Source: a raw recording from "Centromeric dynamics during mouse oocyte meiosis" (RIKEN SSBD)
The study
The collection holds confocal time-lapses of mouse oocytes on SUMO, PIAS ligases, Sgo2 and PP2A at centromeres, and on centromeric cohesion.

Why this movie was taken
It is one of several recordings of oocytes expressing mNeonGreen-PIAS(dn)-Rec8f(nc)-CENP-C, a dominant-negative PIAS tethered to kinetochores through what is, by its name, a non-cleavable Rec8 fragment. Companion recordings use a fragment that is, by its name, cleavable. Left panel: fluorescence, a maximum projection of 10 planes 2.6 µm apart; green is mNeonGreen on the fusion, magenta is H2B-mCherry (chromosomes). Right panel: transmitted light, middle plane only. 0.119 µm per pixel, field 30 µm; 147 frames about 6.02 min apart, 0 to 879 min. The meiotic stage at the first frame is not recorded. Whole-field jumps are probably the microscope re-centring on the chromosomes, and the oocyte may not always be in view. Images are smoothed, gamma 0.8, with one fixed contrast per channel, so a weak channel can show mostly background; bleaching is uncorrected. Three frames are missing and black.
Question the movie was meant to answer (inferred from the record): when the tethered fusion carries the non-cleavable fragment, where is its signal over time, and how do the chromosomes behave during meiosis?

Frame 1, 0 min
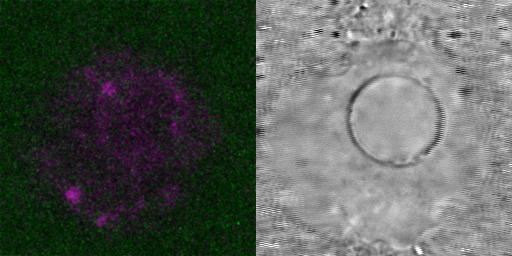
This is a mouse oocyte, whose 20 bivalents are homologous chromosome pairs held together by crossovers and Rec8 cohesin. In normal meiosis I, separase cleaves arm Rec8 so homologues part, while Sgo2-PP2A protects centromeric Rec8 and keeps sister chromatids joined until meiosis II. The PIAS ligases promote SUMO attachment to proteins. Here CENP-C should deliver a dominant-negative PIAS to kinetochores, presumably blunting SUMOylation there. Because the Rec8 linker is, by name, non-cleavable, separase should not release the fusion at anaphase I, so it could persist into meiosis II; the cleavable version would be expected to come off.

The oocyte is still in prophase I arrest, at the germinal vesicle stage. H2B-mCherry fills a rounded nucleus about 22 µm across, so the envelope is probably intact, and the smooth sphere of about 11 µm within it is the nucleolus. The chromatin has not condensed into bivalents: a few brighter clumps, probably chromocentres or other dense heterochromatin, lie mostly toward the nuclear edge amid diffuse signal. No bright chromatin shell surrounds the nucleolus, though the dim H2B signal makes that weak evidence about chromatin configuration. Signal in the mNeonGreen channel is nearly twice as strong in the cytoplasm as over the nucleus and forms no centromeric foci. The fusion is therefore probably already present but kept out of the nucleus, although cytoplasmic autofluorescence could give part of this contrast.

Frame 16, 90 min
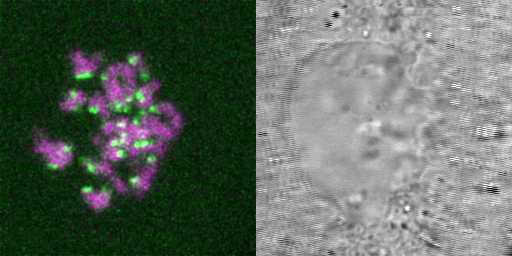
The oocyte has resumed meiosis and passed through germinal vesicle breakdown into prometaphase I. H2B chromatin first withdraws into loose clumps (48-60 min), then compacts quickly into bright bodies, probably bivalents and small groups of them. The nucleolus is smaller and mottled at 60 min and gone by 66 min, as expected when rising CDK1 activity shuts down and disassembles it. The nuclear outline is still smooth at 60 min but ragged and contracted at 66 min, and over the same step the mNeonGreen deficit inside the nucleus disappears, so the envelope broke down between them. A clear zone of former nucleoplasm persists.

The fusion reaches the chromosomes only after this. One spot is visible at 66 min, many foci mark chromosome edges at 72 min, and they brighten steeply to 90 min, consistent with CENP-C delivering the fusion to centromeres. Breakdown probably admitted cytoplasmic fusion, although CDK1-enhanced CENP-C binding or ongoing translation could contribute. A weaker mNeonGreen haze follows the chromosome bodies too, so some fusion probably binds chromatin away from centromeres. The chromosomes are gathering but not aligned. Breakdown this early suggests the oocyte had already been released from arrest at 0 min.

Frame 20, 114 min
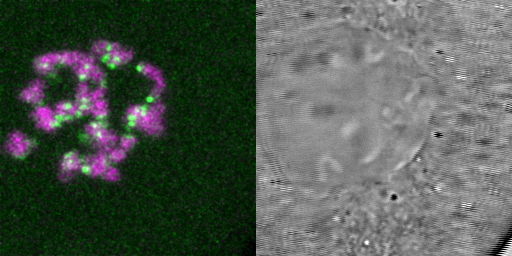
The oocyte is in early prometaphase I, and its bivalents are redistributing rather than aligning. The dense central mass loosens, mostly by 102 min, into separate bodies and short chains around chromatin-free gaps. The whole set still spans about 17-19 µm, so this is rearrangement within the same territory. Growing microtubules from multiple organizing centres probably push and slide chromosomes apart; in other mouse oocytes this precedes a ring-like prometaphase belt (PMC12457643). Spindle microtubules are unlabelled, so the projected gaps do not prove such a belt.

The fusion's centromeric foci have levelled off, though the brightest are at the display ceiling, which would hide a further gain. A fainter mNeonGreen signal, strongest around 102 min, outlines the chromosome arms, so the fusion is enriched at centromeres but not confined to them. One arched bivalent has a focus at each end by 114 min, as expected for telocentric homologues joined through their arms. That could reflect early tension, but does not establish bi-orientation. Foci elsewhere point in varied directions, and no plate has formed.

The organelle-poor zone persists around the chromosomes, so former nucleoplasm and organelle-rich cytoplasm have not fully mixed; its changing outline may partly reflect a shifted focal plane.

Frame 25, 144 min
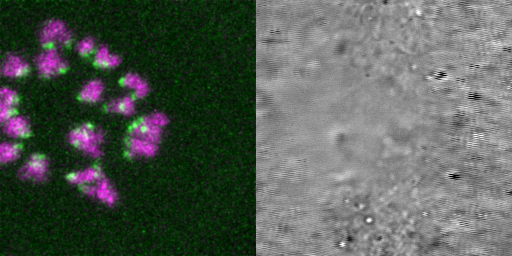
The bivalents are now individualizing and spreading outward, so the oocyte remains in prometaphase I but is more organized. Clusters and chains come apart between 120 and 138 min, leaving mostly separate bodies around open gaps. The set widens from about 17 to 22 µm along its fully visible axis; its other side is cut off by the field, so chromosomes cannot be counted.

Most peripheral bivalents turn their fusion-marked centromeres inward and their arms outward. In other mouse oocytes this arrangement arises when a growing microtubule ball engages kinetochores while pushing arms outward, probably with chromokinesin help. A few bivalents remain central, so this could be a shell or a belt seen obliquely. The arched bivalent's two foci draw closer, both now facing inward, which weakens the earlier suggestion of tension.

The fusion becomes more restricted to centromeres: its arm signal falls to about half its 102 min level while the foci dim only slightly. H2B stays equally bright, so focus is an unlikely cause; loss of weakly bound fusion from chromatin is probable, with some bleaching. The tethering does not prevent individualization. The clear-zone boundary fades, perhaps through cytoplasmic mixing or a focal shift.

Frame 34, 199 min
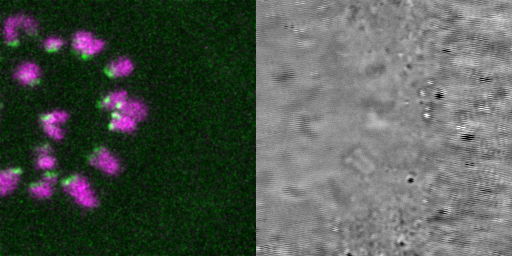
The oocyte remains in prometaphase I, about two hours after envelope breakdown, with its bivalents held in an open ring rather than gathered into a plate. Most keep their fusion-marked centromeres inward and arms outward. The visible span stays about 22-23 µm, so outward spreading has largely stopped. Only a few bivalents lie inside the ring, which favours a belt seen roughly end-on over a full shell, although part of the set is out of view.

Local movement continues: the large inner body resolves into two by 163 min, one of which then moves toward the rim, while several rim bivalents crowd together by 193 min. Kinetochores are probably sliding along the sides of unlabelled microtubules. Where paired foci are resolved, as in the arched bivalent at 163 min, both face inward, so stretching toward opposite poles is not evident. In other mouse oocytes stable bi-orientation takes hours, so this is not evidence of a defect.

The fusion is leaving chromosome arms faster than centromeres. Arm signal drops by about 40% between 150 and 199 min, and foci dim by about a fifth, while H2B and diffuse cytoplasmic mNeonGreen barely change. Slow exchange or bleaching of the bound fusion could dim the foci, but the unequal loss points to weaker binding on arms.

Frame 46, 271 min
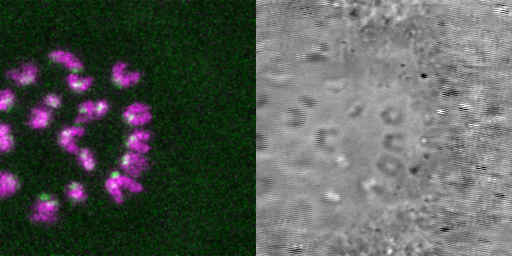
The oocyte is still in prometaphase I, but its bivalents are moving from an open ring into a filled, loosely spaced array. From 223 to 247 min one rim bivalent moves into the cleared centre, and by 247 min another near the lower rim has also moved inward. Some of the filling is only chromosomes entering view; about 18-19 bodies are now visible, with some still cut off. The span narrows slightly, from about 22-23 to 20-21 µm.

Many inner bivalents are now compact, with fusion foci lying over the chromatin rather than on its inward edge. They have probably turned toward the viewing axis, which would fit a belt becoming a plate seen from a pole. Several bivalents lie together in the transmitted-light middle plane, which supports this weakly. The projection cannot prove bi-orientation, since foci at opposite ends would overlap, and a tilted belt remains possible.

The fusion is still centromeric and does not block these movements. Its foci keep dimming slowly, by roughly a tenth over this interval with H2B unchanged, while the faint arm signal has levelled off; gradual exchange or bleaching fits better than an abrupt release.

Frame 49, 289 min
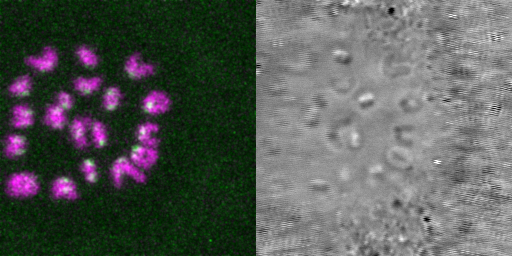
The bivalents are drawing together, and the oocyte remains in prometaphase I. The array now lies almost wholly in view, and its height falls steadily from about 21 to 18 µm. About 19 bodies are distinct; a large one at the rim may be two overlapping bivalents, so this fits the expected 20 with homologues still joined.

Inside the ring, a rod-shaped bivalent slides about its own length to lie beside its V-shaped neighbour, mostly by 283 min, while two crowded rim bivalents separate. Motors and microtubule turnover are probably still repositioning them. Many bivalents across the array show in the single transmitted-light plane, favouring a fairly flat belt or plate seen near its pole.

By 289 min, two small inner bivalents have fusion foci at opposite ends, about 2 µm apart in projection. This could be early stretching, but similar foci shift between frames, and in-plane separation suggests tilted or not yet bi-oriented bivalents. The fusion stays centromeric.

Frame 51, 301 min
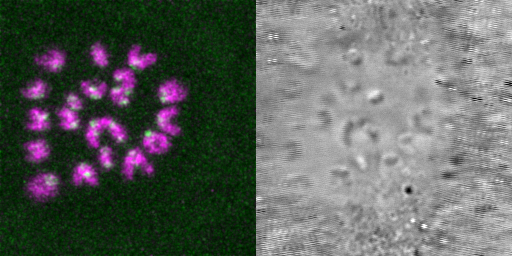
The oocyte remains in prometaphase I, with local bivalent movements inside a stable array. The contraction pauses: the set still spans about 18-19 by 19-20 µm.

The clearest change is one compact inner bivalent, which enlarges by 295 min and becomes a bent, two-lobed body about 4.5 µm long with several fusion foci by 301 min. Either one bivalent is turning into the viewing plane or a second, previously hidden beneath it, is sliding out; the latter would bring the count to 20. The rod and its V-shaped neighbour now form one arch, probably by contact or overlap in projection.

The small lower bivalent loses its clear opposite-end foci at 295 min and partly regains them by 301 min, so they more likely reflect tilting than steady stretching. Several rim bivalents keep V or C shapes with centromeres inward, indicating that full biorientation is not established across the array. The fusion remains centromeric, without clear gain or loss.

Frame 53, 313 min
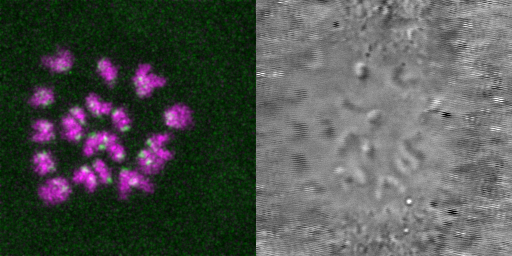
The oocyte remains in prometaphase I, with its bivalents reshuffling inside an array of unchanged size (about 19 µm). The two-lobed inner body resolves into two compact bodies by 307 min, favouring a second, previously hidden bivalent over one turning bivalent. By 313 min one is a rod, while the other has probably moved outward against a V-shaped rim bivalent, which now looks three-lobed; the two could instead have overlapped again. This gives about 20 bodies at 307 min, so homologues are apparently still joined and no anaphase has begun.

The new rod carries fusion foci at opposite ends, about 2.4 µm apart. That geometry fits bi-orientation, but must persist to indicate tension, because similar foci have come and gone elsewhere. Two bivalents on the opposite rim also crowd together, still with centromeres inward, probably by sliding along unlabelled microtubules. The fusion stays centromeric without clear gain or loss; its resistance to separase remains untested before anaphase.

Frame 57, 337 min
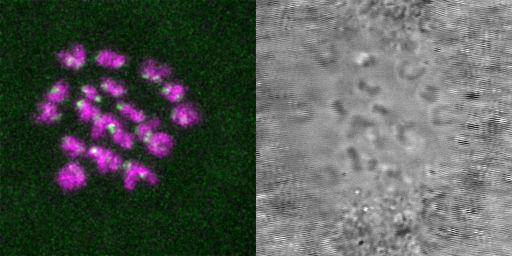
The oocyte remains in prometaphase I, about 4.5 hours after envelope breakdown, and its bivalents keep redistributing without forming a tight plate. The three-lobed rim body splits into two by 319 min, and these slide apart along the rim until one sits beside its round neighbour at 337 min. This supports the earlier reading that an inner bivalent had moved outward. Elsewhere, neighbours crowd and part again, while two lower bivalents apparently overlap, leaving a count still consistent with 20 joined homologue pairs.

From about 325 min, several inner bivalents lie with their long axes roughly parallel. They may be responding to a common spindle axis that has tilted partly into view, but the spindle is unlabelled. The inner rod stays about 3.5 µm long, yet only one end keeps a bright fusion focus, so stable bi-orientation remains unproven. Many rim centromeres still face inward. The array shortens only slightly, from about 19 to 17 µm in height, and the fusion stays centromeric.

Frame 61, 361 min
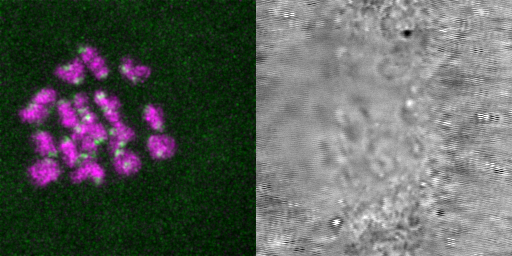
The oocyte remains in prometaphase I, but its inner bivalents are acquiring a more consistent orientation. By 361 min most lie as steep, nearly parallel rods. Much of this turn is shared: the whole array rotates by roughly 14°, almost all of it between 355 and 361 min, as if the chromosome-spindle assembly turned together. Oocyte rotation could do the same. The upper rim rod turns further than its neighbours, so some bivalents also reorient individually.

One small inner bivalent keeps fusion foci at opposite ends, about 2-2.7 µm apart, from 337 to at least 349 min and probably to 355 min, before crowding obscures it. This persistence makes bi-orientation more likely there than in the earlier transient examples, and in other mouse oocytes bivalents near the centre of the equator stretch before those at its rim (PMC12457643). The upper rim rod also shows end foci by 349 and 361 min.

Inner bivalents now pack closely, preventing a reliable count, while some rim bivalents remain V-shaped. The array contracts only slightly, to about 18 by 16.5 µm. The fusion stays centromeric, and no anaphase separation is visible.

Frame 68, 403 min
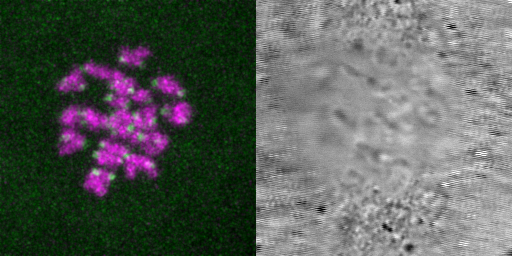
The oocyte is still in prometaphase I, and its chromosome array has turned as a unit while more bivalents line up along a shared axis. The array rocks: it swings back by about 10° at 367 min, reverses briefly, then turns steadily from 373 to 397 min. The net turn is about 25°, opposite to the turn seen by 361 min, and it makes the steep inner rods oblique. A rotating spindle would carry the bivalents together, though whole-oocyte rotation remains possible.

The side-rim bivalent beside the large round one shows opposite-end fusion foci in several frames, about 2.7-3.6 µm apart, and a lower inner one does so at 397-403 min. Since these foci follow the common axis, bi-orientation is becoming more likely for some bivalents. The bottom rim bivalent still has both foci facing inward.

So many rods lying in the image plane weakens the earlier idea of a flat plate seen from its pole; an oblique, loose belt fits better. The array remains about 16 by 18 µm, without tight congression or anaphase, and the fusion stays centromeric.

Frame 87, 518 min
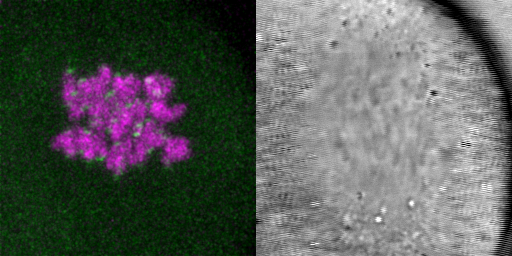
The bivalents have now assembled into a broad metaphase-I-like band across a bipolar spindle. They were still mostly separate at 458 min, but by 482 min they are packed together, and the set shortens from about 16 to 12.5 µm while staying about 16-17 µm wide. Spindle fibres are directly visible in transmitted light from about 476 to 506 min, running across the band. The spindle probably also rotated, bringing an oblique belt closer to side view, so rotation accounts for some of the apparent congression.

Fusion foci mark both pole-facing edges, but many also form rows inside the band at 494-506 min, so the bivalents are probably staggered along the spindle rather than held in one tight plane, although tilt could contribute. At 500 min, one rim bivalent has foci about 3.5 µm apart along the fibre axis, strong support for bi-orientation there. The oocyte edge is now only about 7 µm from the chromosomes, consistent with migration toward the cortex, although turning could contribute.

By 506-518 min the foci are about a quarter dimmer than at 488-494 min, with H2B steady, and the band is looser and lobed, with a shallow central dip. Tilt, bleaching or partial fusion loss could explain the dimming. No gap parts the homologues, so anaphase is not established.

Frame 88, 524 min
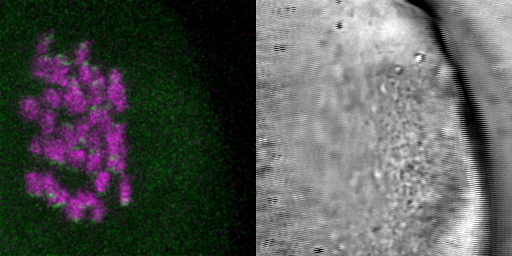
The bivalents have abruptly dispersed along the former fibre axis. This could be the start of anaphase I, but two homologue sets are not yet resolved. In six minutes the array lengthens from about 13 to 22 µm and narrows from about 16.5 to 13 µm, breaking into many small bodies, apparently more than the 20 expected for intact bivalents, though overlap prevents a count. Separase cutting arm cohesin would let homologues part along that axis, but chromosomes still fill the middle instead of forming two clean groups.

Spindle or oocyte rotation could instead have exposed depth previously hidden in the projection. The cortex has changed position and shape relative to the chromosomes, the fibres are no longer distinct, and granular cytoplasm now lies between the chromosomes and the cortex. Sustained opposite movement would distinguish these possibilities.

Faint fusion foci persist on many bodies. Even if homologues are separating, that would not show resistance to separase, because in companion recordings the cleavable fusion also still marks centromeres this early in anaphase.

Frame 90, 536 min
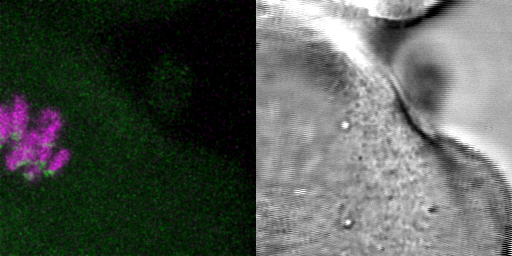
The oocyte has entered anaphase I. By 530 min the homologues form two chromosome sets with a clear gap of about 9 µm between them, so the dispersal at 524 min was indeed early anaphase rather than rotation alone. A gap this wide within six minutes implies that separase has cut arm cohesin and that the spindle is moving the sets apart, so the fusion does not block homologue separation.

The cortex bulges beside the upper set and cuts in level with the gap, which fits polar-body extrusion and furrowing. By 536 min only one set is in view, probably the lower, oocyte-retained one. The faint mNeonGreen round body outside the cortex lacks detectable H2B and is probably a cytoplasmic bleb. Completion of cytokinesis cannot be seen.

At 536 min the visible set carries fusion foci mostly on its far edge, with arms trailing, as expected when centromeres lead poleward. The foci are dimmer than at 518 min, so partial loss is possible, although chromosome movement and geometry could dim them too. Their survival for these first minutes is compatible with a non-cleavable linker but does not demonstrate one: in companion recordings of the cleavable fusion, foci also remain through homologue separation.

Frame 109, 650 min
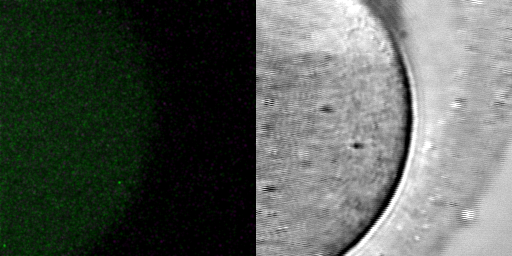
Chromosome behaviour after anaphase I cannot be followed here, because both chromosome sets are out of view at 554 min and in every later frame shown, through 650 min. H2B signal falls to background noise, so this stretch cannot show whether polar-body extrusion finished, whether the retained set reassembled on a metaphase II spindle, or whether the fusion stayed at its centromeres.

What remains in view, probably part of the oocyte, is granular cytoplasm with a smooth, rounded cortex. The furrow-like indentation of 536 min is missing, but a different stretch of cortex is probably being imaged, so this does not indicate failed cytokinesis. The edge shifts inward by about 11 µm between 554 and 650 min and curves more tightly, most likely from drift or a changing focal level rather than shrinkage.

Diffuse mNeonGreen persists in the cytoplasm, indicating an untethered pool. The lack of centromeric foci is uninformative without chromosomes, and is not evidence of release.

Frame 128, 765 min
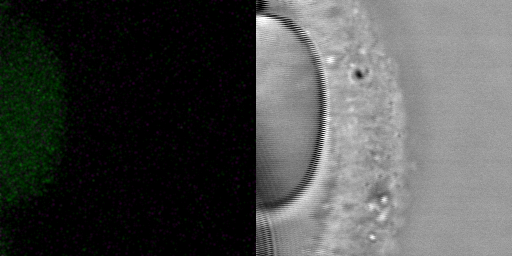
Cytokinesis has apparently produced a first polar body, which now comes into view beside the oocyte and inside the zona pellucida, the granular coat about 9 µm thick. A separate rounded edge appears next to the oocyte at 668 min. By 747 min a smooth-looking cell with its own outline abuts the oocyte, and at 765 min it spans about 23 µm, still cut off by the field edge, a plausible size for a mouse polar body. It was probably extruded after the 530 min anaphase, before coming into view through drift or oocyte rotation, so its appearance does not date abscission. A large cytoplasmic fragment is less likely.

At 741-747 min an H2B patch appears at the field edge, on the small cell's side of the boundary with the oocyte, so it is probably polar-body chromatin; it has left view by 759 min. mNeonGreen over this patch exceeds the surrounding cytoplasm by roughly 30-75%, brightest in one small spot at 741 min. Some fusion therefore seems to remain on polar-body chromatin, but two frames of a cut-off patch cannot assign it to centromeres or show resistance to cleavage. Diffuse mNeonGreen fills the small cell and looks brighter than in the adjacent oocyte, consistent with inherited untethered fusion, although depth may affect this comparison.

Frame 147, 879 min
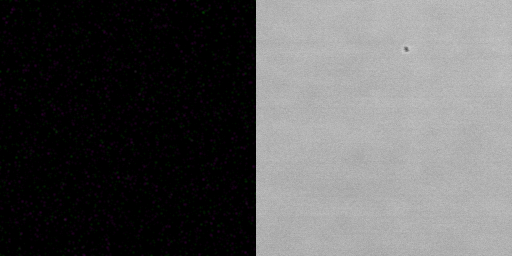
No further meiotic event can be read, because the cells leave the field. At 783 min a small rounded part of the probable polar body remains, still filled with diffuse mNeonGreen and without detectable H2B. By 801 min only the zona pellucida is visible; it carries no detectable mNeonGreen, as expected for an extracellular coat. The zona slides out steadily, its outer edge retreating from about 17 to 5 µm inside the field by 819 min, and only medium remains at 861 and 879 min. Drift of the oocyte or stage explains this better than cell loss or death.

The movie therefore answers its question only in part. The fusion marks centromeres from about envelope breakdown into anaphase I, when homologues separate at 524-530 min and foci persist on the visible set at 536 min; it also coats chromosome arms early and largely leaves them during prometaphase. A brief view of probable polar-body chromatin at 741-747 min still carries some fusion. Whether it stays at the oocyte's centromeres into metaphase II, or affects sister chromatids there, remains untested, and the late loss of signal is not evidence of release.

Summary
In meiosis I, homologues stay joined by crossovers and arm cohesin until separase cuts Rec8, while protected centromeric Rec8 holds sister chromatids together. This oocyte starts at the germinal vesicle stage with mNeonGreen signal excluded from the nucleus. Its envelope breaks down between 60 and 66 min, when the nucleolus disappears and that exclusion ends; many CENP-C-tethered foci mark centromeres at 72 min, and a weaker signal coats chromosome arms, strongest near 102 min. Bivalents individualize and form an open ring by about 199 min, mostly with centromeres inward, as the arm signal fades. They then fill the centre and gradually share an axis (337-403 min), while the whole array rocks one way and back. A broad metaphase-like band on visible spindle fibres forms by 482 min, with staggered bivalents. Bivalents disperse at 524 min, and a 9 µm gap separates two chromosome sets by 530 min, marking anaphase I about 7.7 hours after envelope breakdown. This implies that arm cohesin was cut. A probable polar body comes into view between 668 and 765 min, but the oocyte's chromosomes are out of view from 548 min and the cells leave by 861 min.

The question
The movie answers this partly. Fusion foci are centromeric from 72 min through prometaphase and the metaphase-like band, and still present, though faint, at 524-536 min. The foci dim gradually rather than staying constant, by over a third between 114 and 271 min and again from 506 min, with H2B steady. Persistence into anaphase is compatible with a non-cleavable linker but does not show it: in two companion recordings the cleavable fusion also stays on centromeres through homologue separation. Bivalents individualize, orient gradually and separate their homologues, so the fusion does not block anaphase I; accurate segregation cannot be judged without chromosome counts. Later retention is glimpsed only as fusion signal on a probable polar-body H2B patch at 741-747 min. Metaphase II and sister-chromatid behaviour remain untested.

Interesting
1. The fusion reaches centromeres only when the envelope opens. Signal excluded from the nucleus until 60 min evens out at 66 min, just before foci appear, so entry of a cytoplasmic pool is likely, although autofluorescence contributes an unknown part. Confidence is high for timing, moderate for mechanism. Adding a nuclear localization signal, blocking translation and imaging uninjected oocytes would test it.

2. Early fusion also coats chromosome arms, then leaves them faster than centromeres (arm signal down about 70% from 102 to 199 min, foci by about a third, though the brightest early foci are clipped). Companion oocytes with either linker do the same, so separase is not needed to explain it; weak binding of PIAS or surplus fusion to chromatin could. Confidence is high for the change, low for the cause. Photobleaching recovery on arms and centromeres, and a fusion lacking PIAS, would test it.

3. Anaphase follows a loose, lobed band after hours without a tight plate, and comes later than in the companions checked (about 5.8 and 6.5 hours after breakdown with the non-cleavable linker, 5.0 and 5.3 with the cleavable). Blunted SUMOylation might weaken congression or checkpoint control, but all these oocytes carry dominant-negative PIAS, so viewing angle or normal variation could explain it. Confidence is low. Labelling spindles and Mad2, comparing untethered and catalytically active PIAS controls, and counting chromosomes after anaphase would test it.

